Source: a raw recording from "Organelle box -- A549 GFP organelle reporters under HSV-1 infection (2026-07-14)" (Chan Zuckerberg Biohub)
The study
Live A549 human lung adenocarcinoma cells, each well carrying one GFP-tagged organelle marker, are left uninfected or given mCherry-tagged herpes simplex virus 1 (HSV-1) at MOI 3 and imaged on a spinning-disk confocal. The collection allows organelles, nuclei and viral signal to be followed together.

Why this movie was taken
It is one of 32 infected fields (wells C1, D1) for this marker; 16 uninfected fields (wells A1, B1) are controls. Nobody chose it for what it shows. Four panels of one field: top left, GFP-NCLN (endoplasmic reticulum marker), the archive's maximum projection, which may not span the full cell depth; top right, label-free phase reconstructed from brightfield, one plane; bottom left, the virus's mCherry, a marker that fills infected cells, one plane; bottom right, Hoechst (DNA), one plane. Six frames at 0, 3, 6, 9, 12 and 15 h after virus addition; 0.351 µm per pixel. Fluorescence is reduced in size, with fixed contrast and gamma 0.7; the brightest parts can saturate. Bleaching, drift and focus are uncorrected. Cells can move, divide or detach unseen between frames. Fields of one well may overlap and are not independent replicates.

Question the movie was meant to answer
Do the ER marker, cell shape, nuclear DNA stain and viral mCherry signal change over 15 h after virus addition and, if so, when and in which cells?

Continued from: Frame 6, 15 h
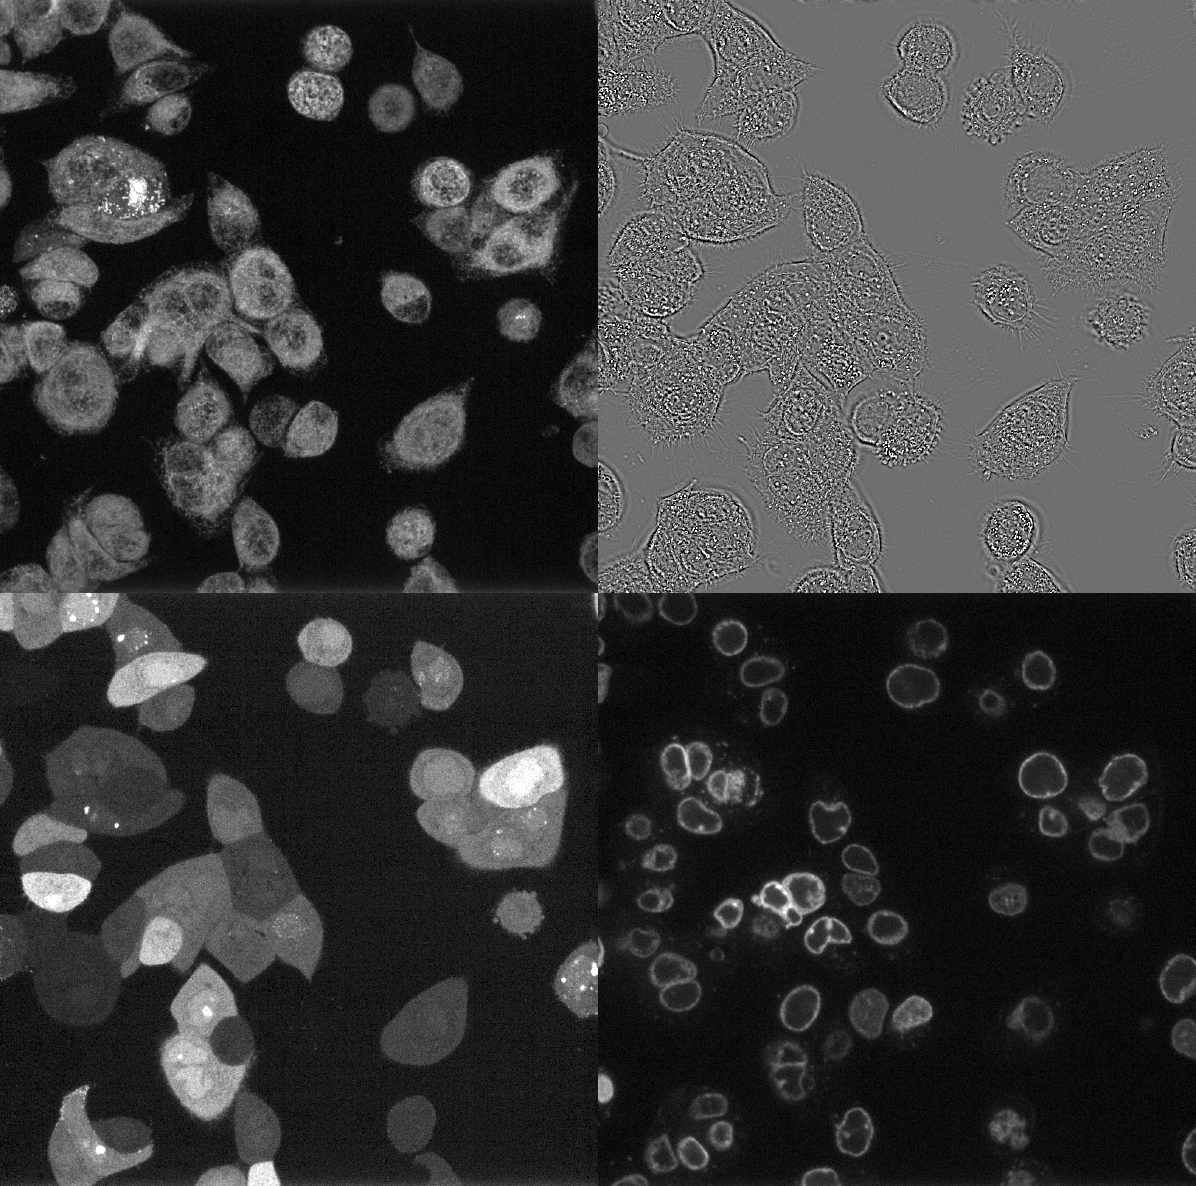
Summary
HSV-1 expresses its genes in the host nucleus, builds replication compartments that push chromatin aside, and draws on the ER to make glycoproteins. At 0 h these A549 cells form a spread, crowded island with mottled interphase nuclei and no clear viral mCherry. By 3 h many cells have rounded or pulled apart, and mCherry is barely detectable in a few; one cell is probably in mitosis and another has probably just divided. By 6 h expression is unmistakable but uneven, and several positive cells carry Hoechst-stained chromatin in rims and partitions around dark interiors, probably displaced by unlabelled replication compartments.

At 9 to 15 h more cells turn positive, through slow primary infection or spread, and more nuclei become thin rims, some of them swollen. Some cells re-spread by 9 to 12 h, but total cell cover never recovers. At 15 h sharp mCherry borders argue against wholesale fusion; two-nucleus outlines with even mCherry leave local fusion possible from 6 h. Blebbing appears by 6 h, even in cells then mCherry-dark. A few cells stay dark with filled nuclei.

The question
Largely yes, for three of the four readouts. mCherry rises from near background at 3 h to about 30, 50, 75 and 92% of cell area at 6, 9, 12 and 15 h, first in the upper and right-hand pairs and two isolated lower balls. Chromatin displacement goes with it: rimmed nuclei make up 6 of 16 measured in positive cells at 6 h, 13 of 20 at 9 h and 26 of 34 at 12 h, against no more than 2 per frame in dark cells and none in three uninfected fields. Cell shape changes first: cover falls from 67% of the field to 53% at 3 h, 41% at 6 h and 36% at 15 h, with similar falls in two other infected fields, while the uninfected fields spread and gain nuclei. Shape loss therefore belongs to the infected wells, although many rounding cells are still mCherry-dark and inoculum effects are not excluded. NCLN changes footprint, ring visibility and texture with shape; its mean brightness falls by about a third, but uninfected fields dim too, so no infection-specific ER change is established. Finer timing, full-depth imaging and a mock or inactivated-virus control are needed.

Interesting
1. Chromatin displacement and mCherry brightness are only loosely matched. The upper-left two-nucleus cell is dim at 6 h over a boldly rimmed nucleus, and the dimmer upper-pair cell has a large, thin rim at 15 h; across positive nuclei the link with brightness is weak to moderate. Replication may advance independently of reporter level. Moderate confidence; image ICP8 or labelled viral DNA alongside mCherry.

2. mCherry-dark or dim bodies sit in sharp hollows of brighter cells, leaving crescents from 6 h; a left-hand pairing and one in the lower cluster persist to 15 h, and two other infected fields show the same. This could be cell-in-cell engulfment or simple overlap in one plane. Low confidence; use z-stacks with a membrane dye and lysosomal marker.

3. NCLN becomes coarsely mottled in several rounded, mCherry-positive cells at 12 to 15 h, notably the upper pair, which was already round but smoother at 6 to 9 h. This could be ER fragmentation or stress, with tighter packing still possible. Low confidence; compare rounded uninfected cells at high resolution, with a second ER marker and stress reporters.

